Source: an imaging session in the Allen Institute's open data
# When the mouse stops, the deeper VIP cells keep going

VIP interneurons are best known as the cells of visual cortex that switch on when a mouse runs. The mouse in this session hardly ran. It sat through 76 minutes of films and made only short, well-separated bouts of movement, which exposed what the cells do once a bout is over.

The answer depended on depth. VIP cells near the surface returned to rest within a few seconds. Many deeper ones stayed mildly active for 15 seconds or more. Below 200 µm a few cells reversed the usual rule altogether: one switched on as movement ended, and two fired large, often simultaneous bursts that thinned out when the mouse moved. Meanwhile every cell followed the film, each with its own pattern. A class often treated as one arousal signal carried several different signals within a single column of cortex.

## The circuit and the experiment

VIP cells are inhibitory neurons named for a peptide they make, vasoactive intestinal peptide. Other work has shown that they inhibit somatostatin interneurons, which in turn inhibit pyramidal cells, so VIP activity can release the local circuit from inhibition (Pfeffer et al., 2013). Locomotion activates them (Fu et al., 2014). They also respond to vision, favouring low contrast (Millman et al., 2020).

Here a five-month-old male mouse expressed the calcium indicator GCaMP6f in its VIP cells. Eight planes of primary visual cortex, each 400 µm wide and lying 50 to 290 µm deep, were imaged about 11 times a second. They held 71 distinct, clearly active cell bodies: 34 shallow (50–120 µm), 20 at middle depth (155–185 µm) and 17 deep (220–290 µm). Silent cells would be missed, so the fractions below apply to active ones.

This was a passive session, with no task. The head-fixed mouse stood on a wheel and watched 28 films once each, then one 81-second film 20 times, then 27 more films once each. The films themselves were not available, so scenes can be named only by their timing. Nor were the videos taken of the eye and face, which leaves the wheel as the only sign of arousal.

The mouse made 31 bouts of movement, often jerky and partly backwards, which filled 7% of the session. Sixteen lasted more than nine seconds and are called long bouts below. Activity is given in SD, the standard deviation of each cell's own signal at rest, with zero as its resting average.

## 1. The after-effect of movement grows with depth

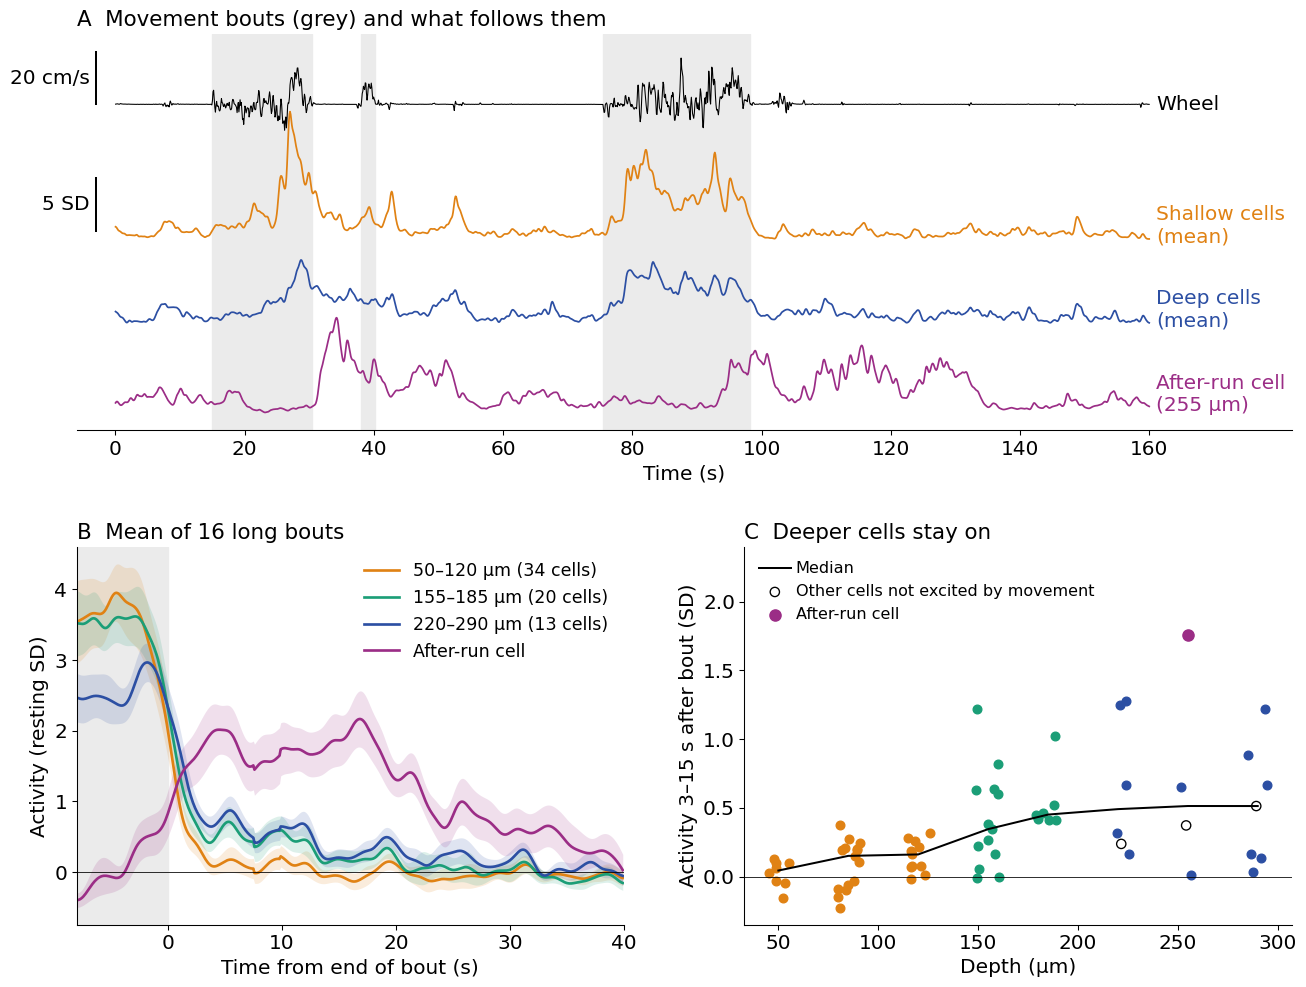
The familiar result held. Movement excited 67 of the 71 cells, including all 54 above 200 µm, and the typical cell roughly doubled its fluorescence. Shallow and middle cells tracked the wheel closely, with a median correlation of 0.52 and a lag of 0.3 seconds. The 13 excited deep cells tracked it more loosely, at 0.35 with a lag of 1.2 seconds.

The order reversed when the wheel stopped (panels B and C). From 3 to 15 seconds after a long bout, shallow cells averaged 0.09 SD, middle cells 0.45 SD and the excited deep cells 0.57 SD. Shallow cells thus kept 3% of their activity during the bout, middle cells 14% and deep cells 26%. In the deep cells the remainder had faded by about 30 seconds. Most of the rise with depth came between 120 and 185 µm, and the middle and deep groups overlapped widely.

Across all cells, the rank correlation between depth and this after-activity was 0.60, a value reached once in 1,000 tries with the bout times shifted. Deep cells exceeded shallow cells after all 16 long bouts. Before the bouts the three groups were level, at about 0.3 SD while the mouse fidgeted. With fidgets left out, all three were near zero beforehand and stood at 0.0, 0.3 and 0.6 SD afterwards. Cells also kept their individual standing: after-activity in the first eight bouts predicted that in the last eight with a correlation of 0.76.

Slow calcium clearance does not explain this, because ordinary transients fell by half in about 0.3 seconds in all three groups. The surrounding mesh of VIP processes, the neuropil, showed the same gradient, but the cell bodies kept theirs when its light was subtracted. Two things temper the result. Some deep cells had no after-activity at all. And deep cells were not clearly slower to start, reaching half their peak 1.8 seconds into a bout against 1.4 seconds for the rest (p = 0.16).

One possible cause is a neuromodulator that outlasts the movement. In other mice, activity in cholinergic axons decays slowly after walking ends, along with the pupil, while noradrenergic activity drops quickly (Reimer et al., 2016). My guess is that deeper VIP cells give more weight to the slow signal and shallow ones to a fast, movement-locked input. If so, the targets of the deeper cells would stay disinhibited well into the following rest.

## 2. One cell switches on as movement ends

A cell at 255 µm had the after-effect with almost none of the usual response (purple in the figure above). During the first five seconds of a long bout it sank to 0.5 SD below its resting level. Around the end of the bout it switched on, sometimes before the wheel had stopped. It averaged 1.8 SD from 3 to 15 seconds afterwards, 1.2 SD from 15 to 30 seconds, and 0.2 SD over the next 15 seconds. Yet its correlation with ongoing movement was −0.03, so by the usual measure it would count as indifferent to running.

It was more active after than before in 15 of the 16 long bouts. Across all 31 bouts, its response grew with how much the wheel had turned (rank correlation 0.70). This mostly separated short bouts, which left about 0.5 SD, from long ones, among which extra travel added little. The cell also answered to vision: one stretch of the repeated film drove it to 1.3 SD with no recent bout. Its activity was therefore a coarse and ambiguous sign that the mouse had just moved.

Two opposed inputs would produce this shape. A slow excitation could build during the bout while a fast inhibition masks it, and stopping would remove the inhibition first. The inhibition might come from neighbouring VIP cells, which are most active during the bout. This is a guess from one cell, though it would make the cell an extreme case of the depth gradient.

## 3. Two deep cells burst together at rest

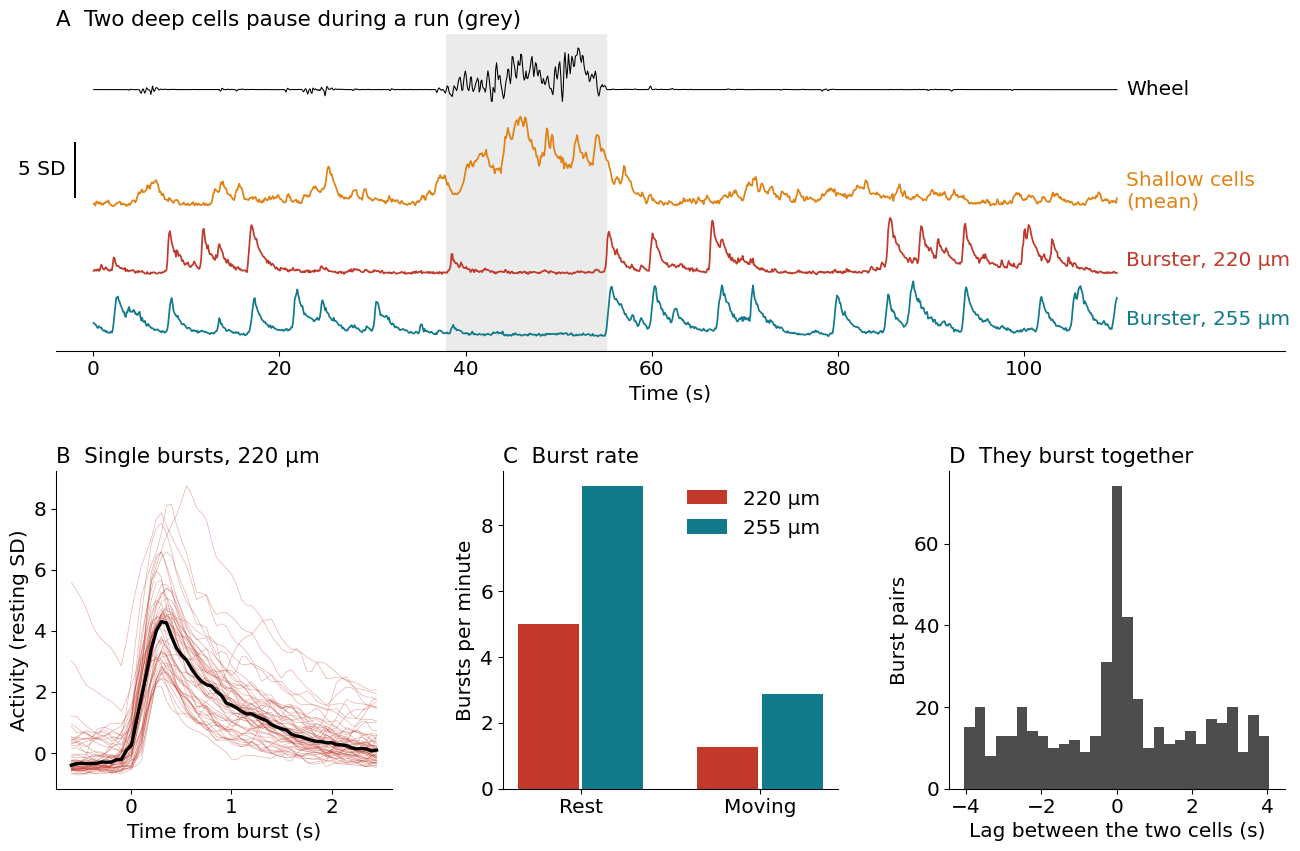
Two cells, at 220 and 255 µm and about 90 µm apart sideways, produced large, stereotyped calcium events from a quiet baseline. I call these bursts, although spikes were not recorded. Each rose in about 0.3 seconds and fell by half in about 0.6 seconds, and their size varied by only about a quarter. The upper cell made 343 and the lower cell 653. Intervals shorter than 1.5 seconds were about a third to a half as common as random timing predicts, as though each burst needed a recovery period.

These were the only two cells significantly suppressed across movement bouts. The upper cell dropped from 5.0 bursts a minute at rest to 1.3 during movement, and the lower cell from 9.2 to about 3 (both p < 0.001).

They also fired together (panel D). Of the upper cell's bursts, 38% fell within 0.3 seconds of a burst in the lower cell, against 8% by chance. The film accounted for only part of this. During the repeated film, 36% of bursts coincided within a showing, compared with 17% when the two cells were taken from different showings. Nor were they one cell seen twice. Each often burst alone at nearly full size, 149 and 454 times, with no visible copy in the other.

Some VIP cells burst in brain slices, and acetylcholine or serotonin can switch them to steady firing (Prönneke et al., 2019). Such a switch could end the bursts during arousal. However, calcium in both cells fell during movement, so plain inhibition explains the pause at least as well. Their synchrony could come from a shared input or from electrical coupling, and the recording cannot say which.

Together with the after-run cell and one cell unrelated to movement bouts, this pair makes four exceptions among 17 deep cells, against none among the 54 above. That location is unexpected. A study that matched activity to gene expression also found a VIP type less active during running, but it was a putative layer 1 type (Bugeon et al., 2022). The molecular identity of the four cells here is unknown, and stray labelling of another cell type cannot be excluded.

## 4. A three-millimetre twitch recruits most of the population

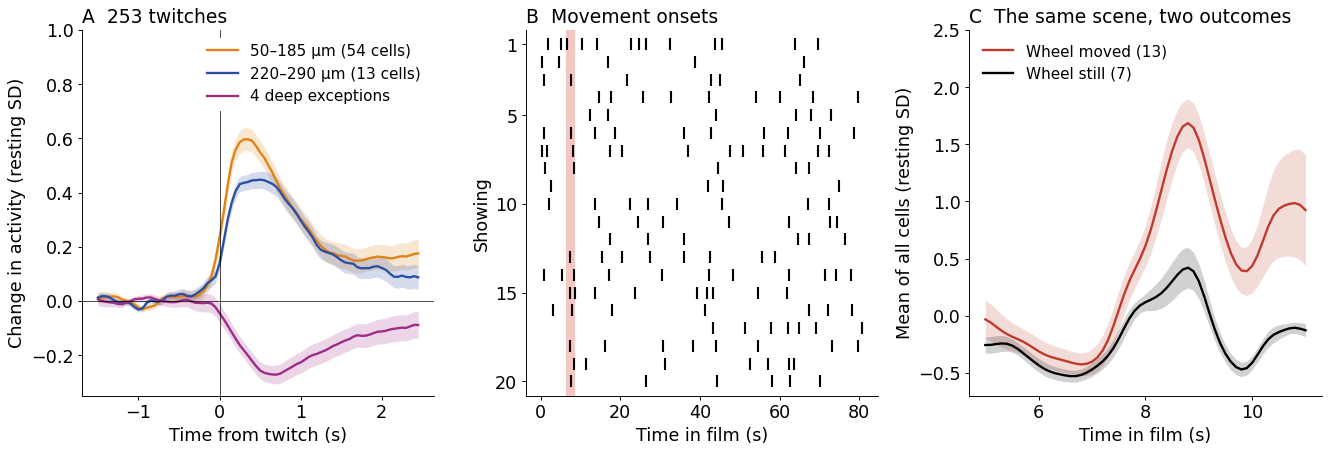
Between bouts the mouse made 253 isolated twitches. These typically lasted a quarter of a second and rocked the wheel backwards and then forwards, by 2.7 mm in all. Such tiny movements excited 61 of the 71 cells. The population began to rise as the wheel moved and peaked 0.3 to 0.4 seconds later at 0.5 SD, about a fifth of its level during a full bout. Most of the rise was gone within 1.5 seconds. The size of the twitch mattered little (rank correlation 0.17).

The four deep exceptions went the other way (panel A), three of them significantly. The split within the population therefore appears even for the smallest movements.

A jolt of the brain under the microscope is an unlikely explanation. Cell bodies brightened by a median of 14% after a twitch, while bright, inactive specks in the same images dimmed by 2%. The film did not explain it either: during the repeats, allowing for the average film response reduced the twitch response only from 0.49 to 0.46 SD.

Fidgets are known to engage many excitatory cells in visual cortex (Ramadan et al., 2022). The speed of the VIP response, and its weak dependence on size, suggest a signal that announces the start of an action or a jolt of arousal. Much of it would be filed as rest if only running were counted.

## 5. The film moves both the cells and the mouse

The twitches were not all spontaneous. Movements clustered at particular moments of the repeated film (panel B above; p < 0.01). On 12 of the 20 showings, the mouse began to move between 6.5 and 8.5 seconds in, whereas an average two-second stretch drew a movement on about four. A stretch near 43 seconds was about as effective, and which moment stands out most depends on how small a movement is counted. At the early scene, six movements began within the same 0.3 seconds. That reaction did not wear off, occurring on seven of the last eight showings.

One of the two largest resting peaks of the VIP population followed at 8.8 seconds, and about 15 cells had their strongest film response near that moment. On the 13 showings with any wheel movement around this scene, the population rose by 2.0 SD. On the seven without, it rose by 0.9 SD and peaked at the same time (panel C; p < 0.01).

The scene may reach VIP cells by two routes, directly through vision and indirectly by startling or alerting the animal. Or an already alert mouse may be both readier to move and more responsive. An average over showings would label all of it a visual response, although the peak was less than half as large when the wheel stayed still. Even that remainder could include movements of the face or eyes.

## 6. Each cell has its own response to the film

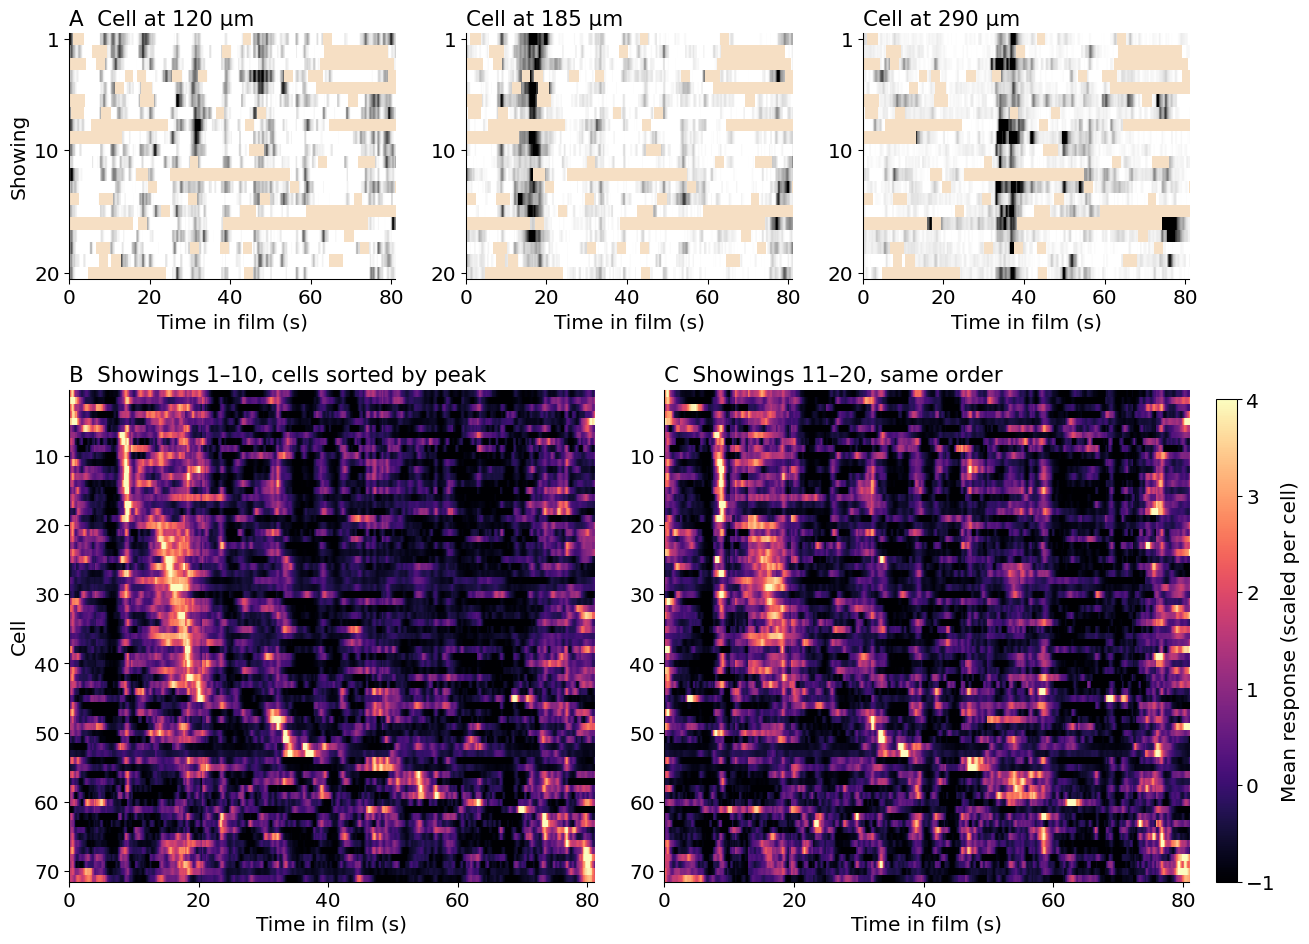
Behaviour was far from the whole story. With the mouse at rest, all 71 cells followed the repeated film more consistently than chance. Panel A shows three of them, with periods around movement masked in tan. One responded at many brief moments, one mainly to a stretch near 16 seconds, and one mainly to a stretch near 36 seconds.

A cell's average response on odd showings matched that on even showings with a median correlation of 0.82. The match was still 0.74 with every detected twitch left out, and 0.76 after discounting the neuropil. Single showings were noisier, with the film predicting a median 27% of a cell's resting variance. Unlike the movement signals, this reliability did not differ with depth: 0.80 above 200 µm and 0.83 below.

The cells shared some preferences. Besides the group that peaked near 9 seconds, 19 peaked between 13 and 18.5 seconds. But removing the signal common to the population barely lowered reliability, to 0.79. The 71 cells together identified which of the film's 81 seconds was on the screen 70% of the time in held-out showings, where guessing gives 1.2%. Above 200 µm, neighbours were only modestly more alike than distant cells, with film responses correlating at 0.43 within 75 µm and 0.30 beyond 250 µm.

Whether movement amplifies these patterns remains open, because the repeats held less than two minutes of it. The fast, film-locked part of the response was about twice as large during bouts, but the excess came almost entirely from two showings and nearly vanished when taken relative to the cells' raised fluorescence. A readout built on resting activity fell to 32% correct during movement.

Each VIP cell probably pools a different sample of nearby visual neurons, with a shared state signal acting on top. Any disinhibition these cells deliver would then depend on what is on the screen as well as on what the animal is doing.

## 7. Twenty showings leave the preferences nearly unchanged

Over 27 minutes of repetition, the cells kept their patterns (panels B and C above). The first ten showings matched the last ten with a median correlation of 0.78, within the range for random halves of the showings. Showings far apart in time were as alike as neighbouring ones. For 65 of the 71 cells, the late response that best matched the early one was the cell's own. A readout built on early showings named the right second 57% of the time in late ones, about as often as with random halves. A cell's single best moment was less dependable, staying within a second in only 35 cells, but interleaved showings did no better (37 cells).

The brightness of the cells was far less stable. Between the early and late parts of the session, 25 cells dimmed and 20 brightened by more than twofold. Their apparent responses changed in step with their resting brightness (rank correlation 0.94). This almost certainly reflects tissue drifting through the focal planes, and it could easily be mistaken for plasticity. The activity values in this account allow for it. Drift affected shallow cells far more than deep ones, but the depth gradient in after-activity was the same whether cells were in their bright or their dim phase.

VIP cells respond strongly to novel images and change their behaviour once images have become familiar over days of training (Garrett et al., 2020). Minutes of passive repetition did little here. Resting activity was less than 0.1 SD lower in the last five showings than in the first five, with no reliable trend, although allowing for drift could hide a slow decline. The first new film after the repeats drew some of the highest resting activity of the 55 single films. But a few others did about as well, so its content could explain this as easily as its novelty. The stable patterns probably reflect established wiring that needs longer experience, or a task, to change.

## What this column suggests

In this one mouse, VIP cells at every depth carried a stable, individual account of the film. What varied with depth was their relation to action. Shallow cells reported that the animal was moving now. Many deeper cells also reported that it had moved recently, and a few were most active when it was still.

The pyramidal and somatostatin cells downstream were not recorded, so the consequences for the circuit remain inferred. The deep sample is also small, and its most striking members are single cells. The clearest next test is to set these cells against the pupil. If lingering arousal sustains the deeper cells, their after-activity should fade as the pupil narrows, while the shallow cells should already be quiet.

